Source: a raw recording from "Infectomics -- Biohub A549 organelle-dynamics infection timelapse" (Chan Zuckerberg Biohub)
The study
Live A549 human lung adenocarcinoma cells carrying fluorescent reporters are imaged in 3D over time on Mantis, a combined label-free and light-sheet microscope. In this experiment, 45 fields received dengue virus at MOI 5 and 9 fields in well A2 are uninfected controls. The collection pairs organelle markers with label-free images. Nobody selected this field for what it shows, and it may be uneventful.
What is filmed: cells given dengue virus, MOI 5. Left panel: fluorescence, with TOMM20 (mitochondria) in green and pAL40, a viral infection reporter, in magenta. From general knowledge, not the record, such sensors are anchored in the endoplasmic reticulum and move into the nucleus once cut by the viral protease. Right panel: label-free phase of the same field, one plane. There are 67 frames, 30 min apart, from 4 to 37 h after infection (taking the archive's hours post perturbation as the first frame); 0.227 µm per pixel. Fluorescence is a projection that may not span the full cell depth, shown at gamma 0.7 with fixed contrast; the brightest parts can saturate. Bleaching, drift and focus are uncorrected. Fields of one well can overlap.

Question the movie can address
Do reporter location, mitochondria and cell appearance change over time, and if so when and in which cells?

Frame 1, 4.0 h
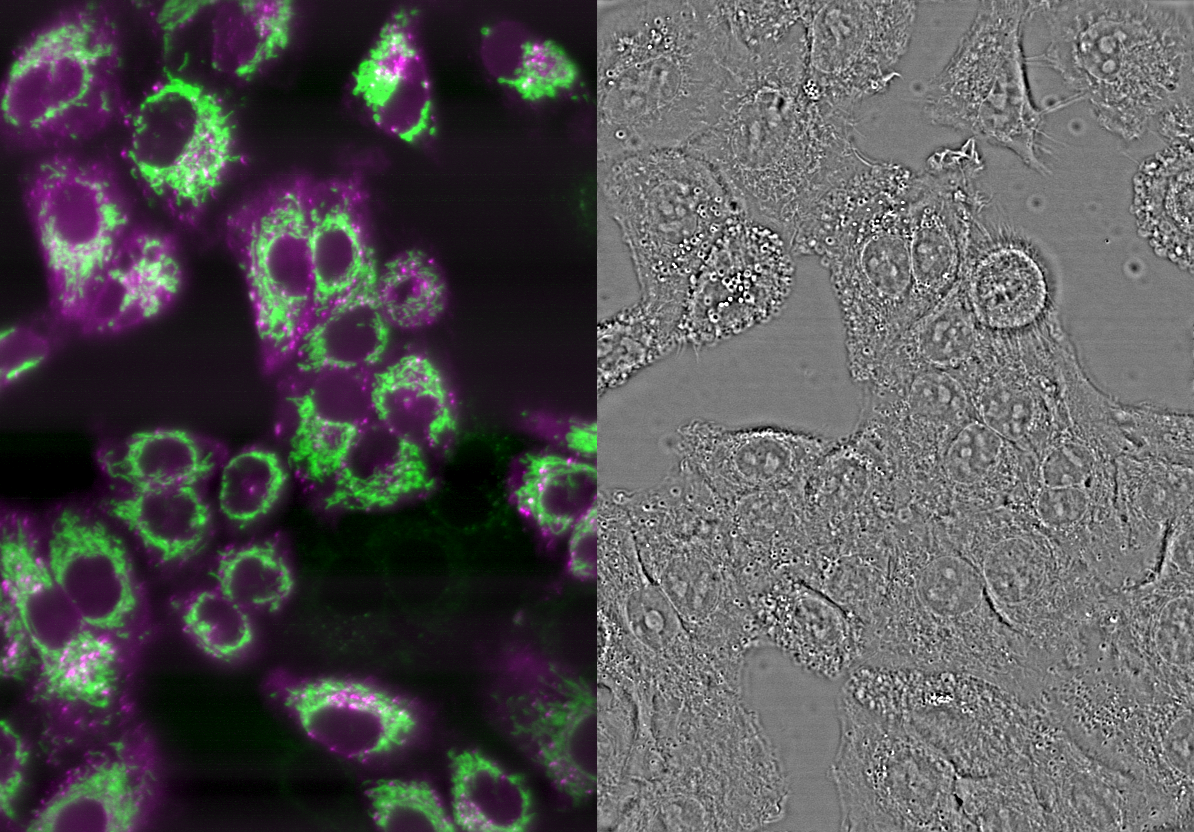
These A549 lung epithelial cells are at 4 h after dengue addition, probably before most could have made much viral protein. In general, dengue enters by endocytosis, releases its RNA genome and has it translated at the endoplasmic reticulum, where the NS2B-NS3 protease helps cut the polyprotein and replication compartments form. If pAL40 works like similar sensors, that protease would free it from the ER and send it into the nucleus. TOMM20, an outer-membrane import receptor, outlines the mitochondria; other studies report that dengue proteins can either elongate or fragment them.

For now, most mitochondria form thread-like networks around the nuclei, as in healthy adherent cells. The reporter lies mainly in the cytoplasm as haze and puncta. Several nuclei carry a faint signal, perhaps from overlying cytoplasm in the projection or uncleaved background, so only a clear rise there would suggest cleavage. Expression is uneven: the phase image shows cells in the lower centre with almost no label, whose infection the reporter cannot reveal.

The cells spread in a patchy sheet with distinct nucleoli. One has rounded up amid retraction fibres, with short, scattered mitochondria, probably for division. A vesicle-filled neighbour may be stressed, but infection cannot be inferred from this.

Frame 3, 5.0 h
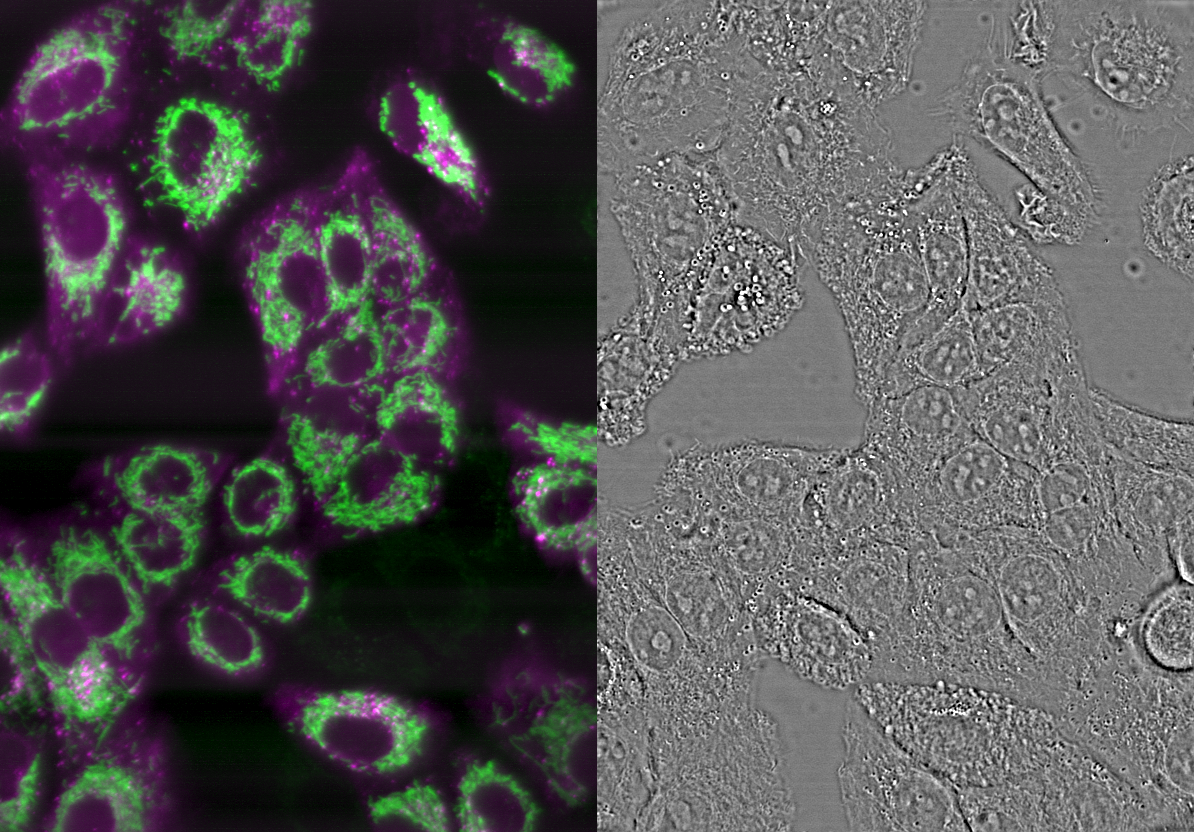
The rounded cell has divided, confirming the earlier guess: by 4.5 h two daughters lie in its place, and by 5.0 h they have flattened back into the sheet with distinct nuclei and nucleoli. Their short, scattered mitochondria have become longer threads around the new nuclei. In other cells, CDK1 activates the fission protein Drp1 in mitosis so mitochondria can be shared out, and fusion rebuilds the network afterwards; that probably happened here, so this fragmentation needs no viral explanation. A second, barely labelled cell has now rounded up at the right edge, perhaps also to divide. Dengue addition has therefore not stopped the cell cycle in at least one cell, though whether that cell is infected is unknown.

An isolated cell near the top has stretched out and shifted, its mitochondria packed beside the nucleus, as a crawling cell would. No nucleus, including the daughters', clearly gains reporter, so protease cleavage is still not detectable.

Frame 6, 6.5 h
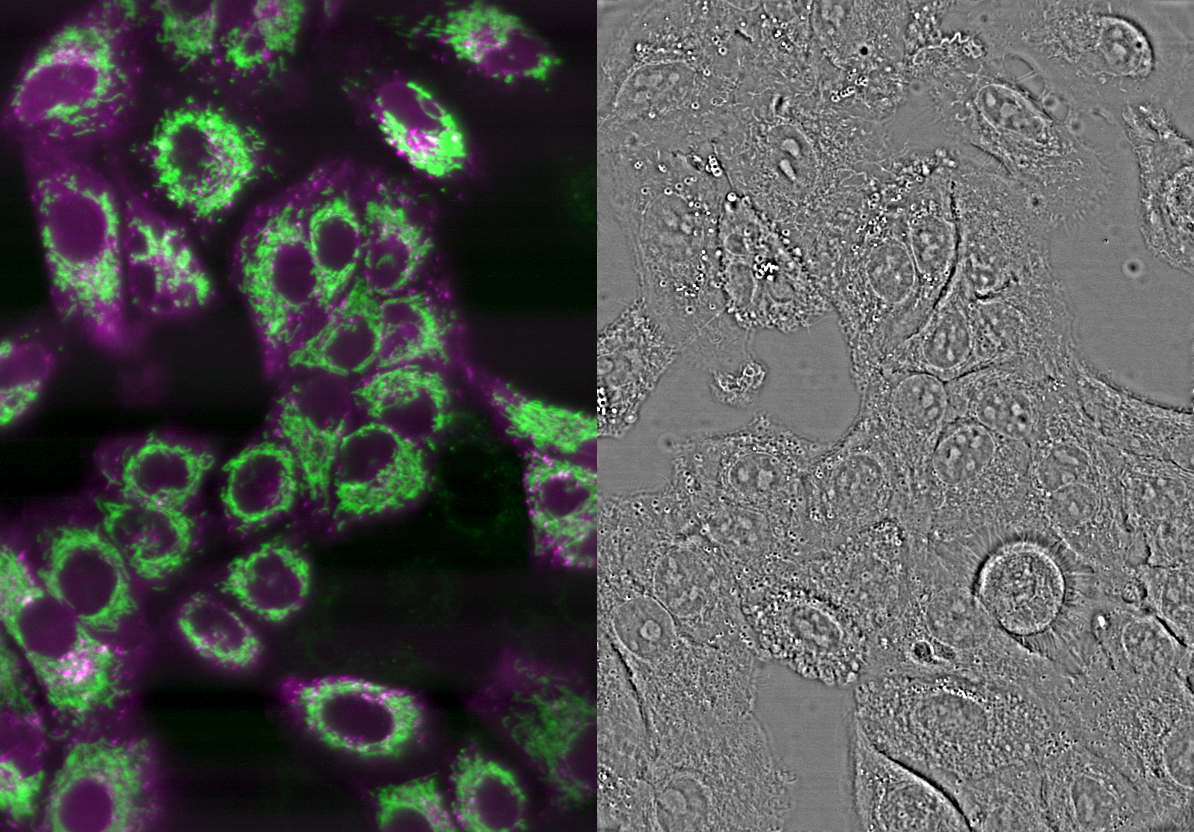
Cell turnover and crawling still dominate, with no detectable sign of viral protease. The cell that was round at the right edge has respread, beginning by 5.5 h, consistent with completed division, though the field edge hides part of it. Another barely labelled cell in the lower sheet was flat at 6.0 h and is round by 6.5 h, ringed by retraction fibres. These are adhesive tethers that typically guide respreading after mitosis, so it is probably entering division rather than dying.

The isolated upper cell has shortened from its stretched form and spread a broad, thin margin. Its reporter gathers into a bright patch beside the nucleus, among clumped mitochondria. This could be ER or other membranes crowded near the centrosome; it is not nuclear entry. The vesicle-filled cell has flattened, with fewer prominent vesicles and its short, thick mitochondria more dispersed, so it may be recovering from stress or simply respreading. Elsewhere, mitochondrial networks rearrange but stay largely thread-like.

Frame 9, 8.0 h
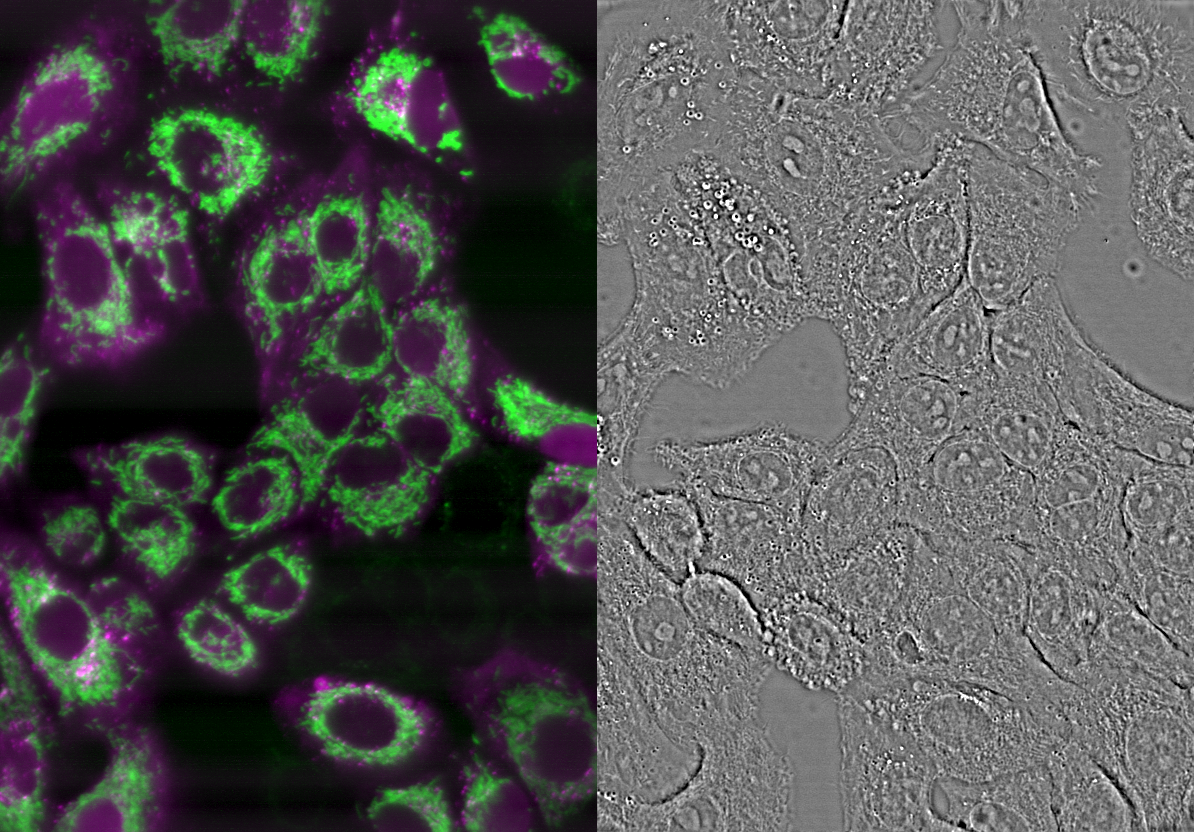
Division is still the clearest activity, so dengue addition has not stopped the cycle in this field by 8 h. The barely labelled cell that was round at 6.5 h respread by 7.0 h, supporting mitosis rather than death. A TOMM20-labelled cell on the left rounds up at 7.5 h and is two adjoining daughters at 8.0 h. Its network, threaded around the nucleus at 6.5 h, is now divided into two small, patchy clusters, as expected when mitochondria are shared out in mitosis.

The vesicle-filled cell has large, prominent vesicles again, crowded beside its nucleus with its mitochondria. My suggestion that it was recovering now looks doubtful; persistent endolysosomal swelling or lipid storage is possible, and a link to infection is unproven.

The isolated upper cell has polarised, its nucleus and mitochondria on opposite sides. Its nucleus carries more visible reporter haze, but shifted thickness or overlying cytoplasm could explain this. The reporter-filled nucleus at the right edge has mostly moved into view. Neither establishes protease cleavage.

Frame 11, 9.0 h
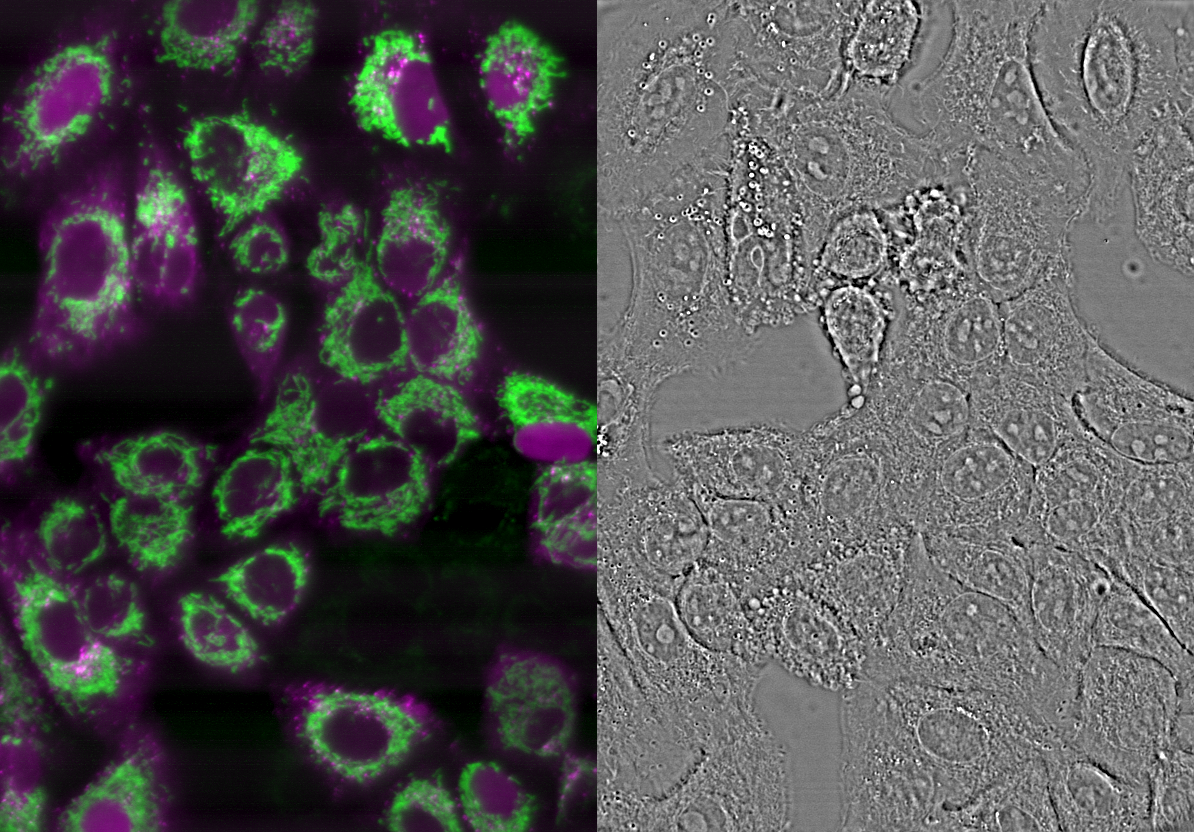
A cluster of cells passes through mitosis, so dengue addition still has not blocked division in this field. Two neighbours in the upper centre sheet round up together by 8.5 h, their mitochondria becoming sparse and patchy. By 9.0 h one appears to have yielded two small daughters, each with a partial mitochondrial ring, the lower one tapering to a tail still attached at the gap. The other is lobed and blebbing around curled mitochondrial threads. Cortical contraction can cause blebbing late in mitosis, but apoptosis is possible; respreading or shrinkage will distinguish them.

A lower-right cell rounds at 8.5 h and has flattened by 9.0 h, probably after division, while a cell at the top remains rounded. The left-hand daughters have respread, with mitochondrial threads around each nucleus, fitting post-mitotic fusion.

Reporter is starting to move into one nucleus. In a spread upper-left cell it was about as strong as the surrounding haze at 6 h and is more than twice as strong by 9.0 h, while that haze fades. Loss outside with gain inside is what cutting an ER-anchored sensor should do; a similar dengue sensor began entering nuclei about 8 h after infection (PMC9640912). The right-edge nucleus is also filled, but it only recently came into view.

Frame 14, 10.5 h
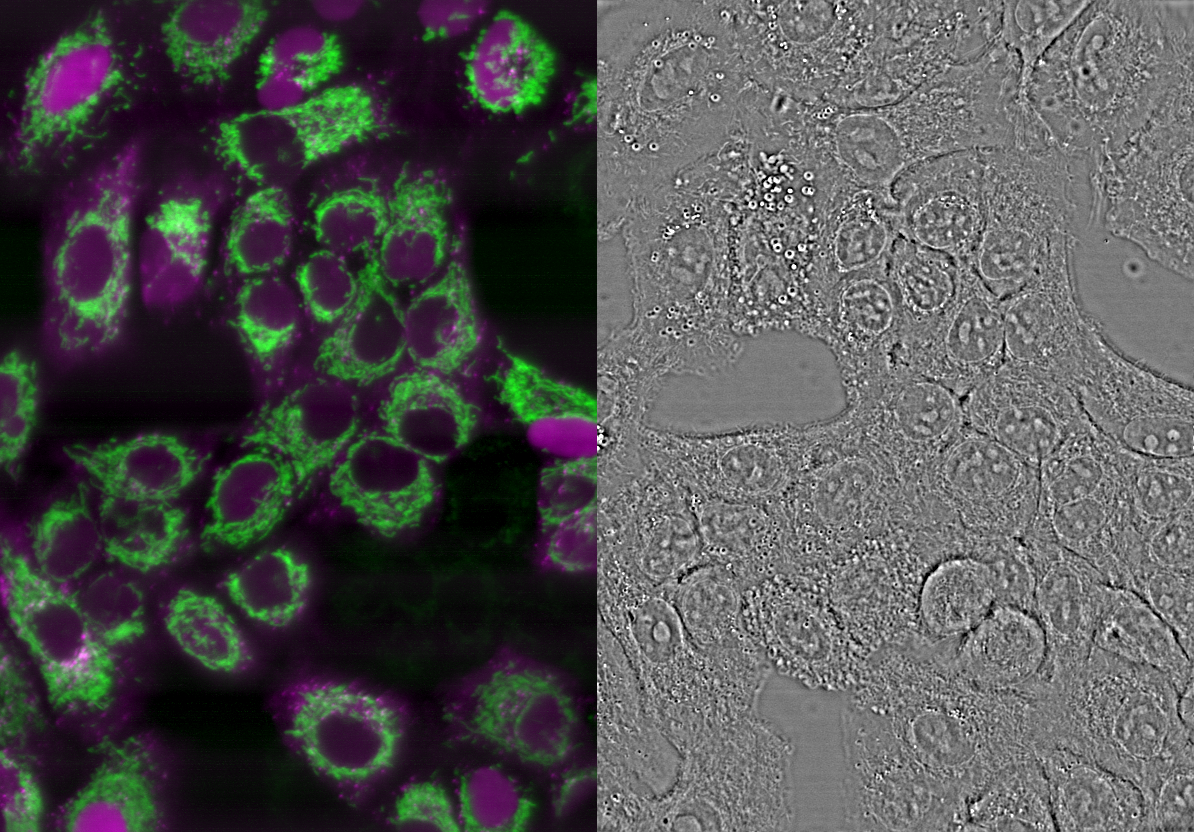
Cell division runs to completion here, while reporter builds up in the nuclei of at least two flat cells, good candidates for viral protease activity. The blebbing cell was in mitosis: it becomes two daughters by 9.5 h, ruling out the apoptosis I had left open. Both pairs respread by 10.5 h, their sparse mitochondria extending into threads around the new nuclei, consistent with renewed fusion and spreading.

A barely labelled lower cell rounds by 10.0 h with a central band, probably the metaphase plate, and is two daughters by 10.5 h. That speed suggests a satisfied spindle checkpoint and normal cytokinesis.

The upper-left nucleus gains about 40% more reporter between 9.0 and 10.5 h and a lower-left cell at the field edge gains about as much or more, while both cells stay spread and most nuclei remain dim. Rounding cannot explain this, and higher expression should brighten the cytoplasm too, which it does not, so cleavage and import fit best. The upper-left cell keeps threaded mitochondria. The isolated upper cell crawls out through the top edge by 10.5 h. The vesicle-filled cell still has mitochondria bunched on one side of its nucleus, below compact vesicles, suggesting lasting organelle redistribution of unknown cause.

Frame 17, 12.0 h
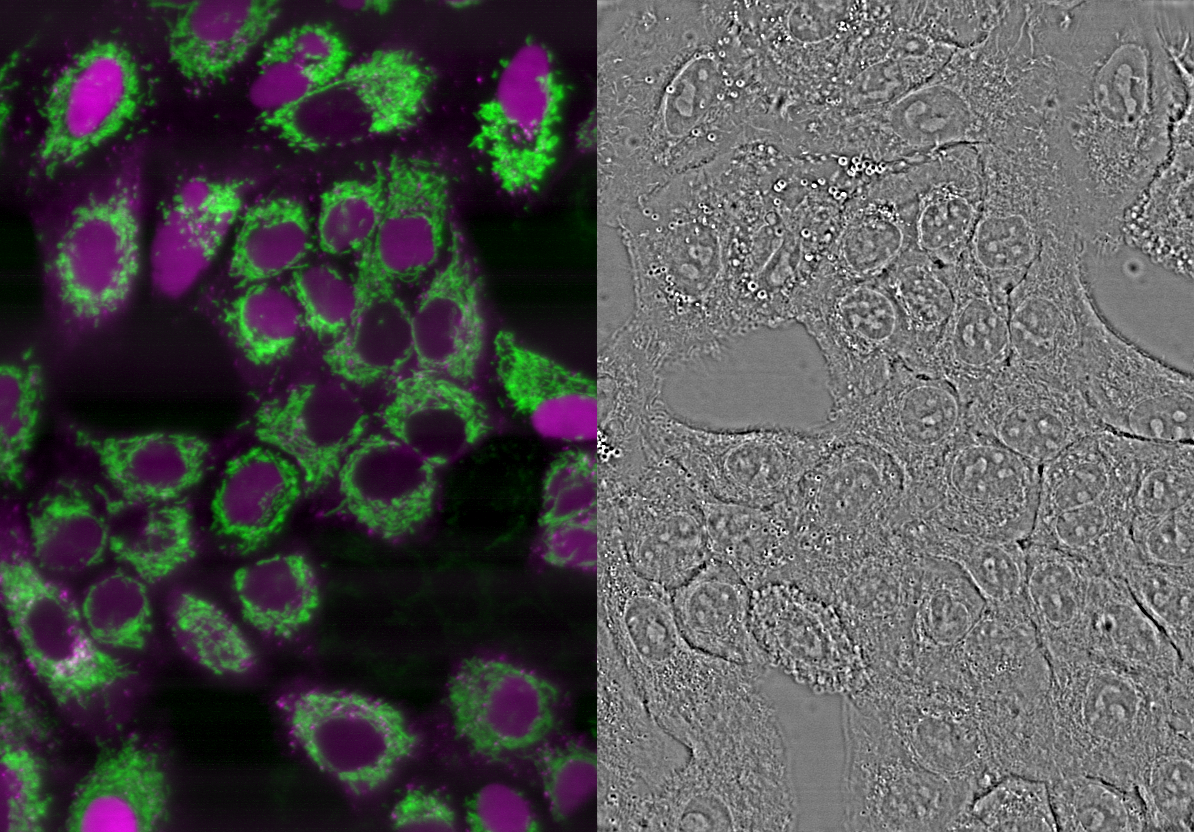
Nuclear reporter is now rising in several cells, as expected if viral protease is cutting the sensor in more of them. Between 11.0 and 12.0 h it strengthens in some of the recently divided central cells, a lower-right cell and the vesicle-filled cell, while nearby nuclei stay dim. In uninfected fields of this experiment, nuclei stay weaker in reporter than their cytoplasm throughout, so the sensor does not gather there by itself. Asynchronous infection would give this patchwork.

A cell near the upper-right corner, neighbour of the isolated cell that crawled out of view, elongates and moves its mitochondria to one side of its nucleus, exposing strong, uniform reporter inside. Uncovering accounts for part of the gain, but the nuclear location is convincing. Its mitochondria look short and thick, whereas the central cells keep threads, so there is no shared mitochondrial response.

The vesicle-filled cell's mitochondria disperse into short pieces beside a small second reporter-positive body, perhaps a nuclear lobe. A lower-left cell keeps a beaded margin with mitochondria crowded over its nucleus, probably a sign of stress. The barely labelled daughters flatten by 11.0 h, and no new division is evident.

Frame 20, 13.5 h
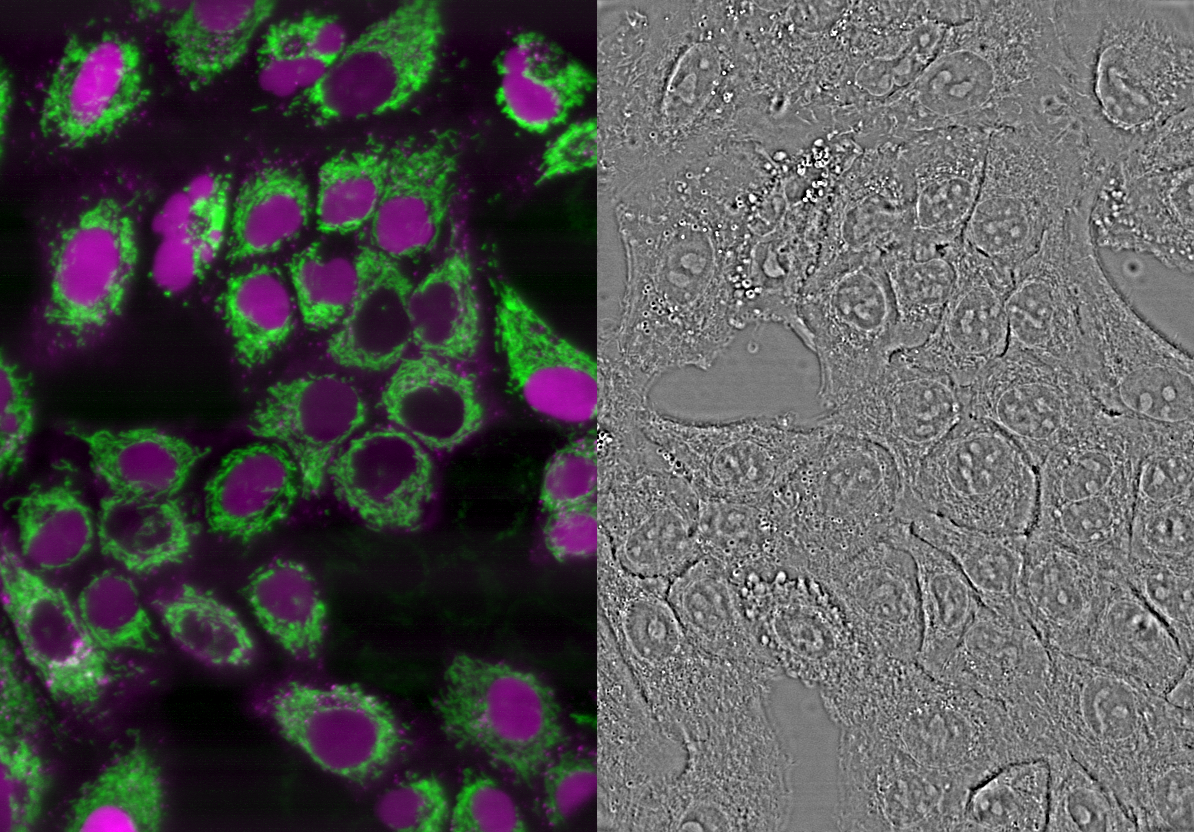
Nuclear reporter keeps building in more cells, now including some that have not just divided, which strengthens the case for viral protease activity. A spread lower-centre cell had a dark nucleus at 12.0 h and roughly doubles its nuclear reporter by 13.5 h. Post-mitotic recovery of nuclear import cannot explain that, and new expression alone should leave the sensor outside the nucleus, as it does in uninfected cells. In the upper-left sheet, one nucleus brightens as the haze around it fades, as expected if ER-anchored reporter is cut and imported. Several neighbours in the centre stay dark, consistent with asynchronous infection. The brightening central cells keep threaded mitochondria, so any cleavage precedes obvious network collapse there.

The vesicle-filled cell's reporter gathers into several bright lobes, with its mitochondria squeezed to one side. The upper-right cell's nucleus bends around a mitochondrial clump. Crowded organelles or cytoskeletal tension may be deforming these nuclei; infection as the cause is unproven. The contracted lower-left cell grows larger marginal blebs or vesicles but keeps a dark nucleus with nucleoli, favouring stress over mitosis. No new division is evident.

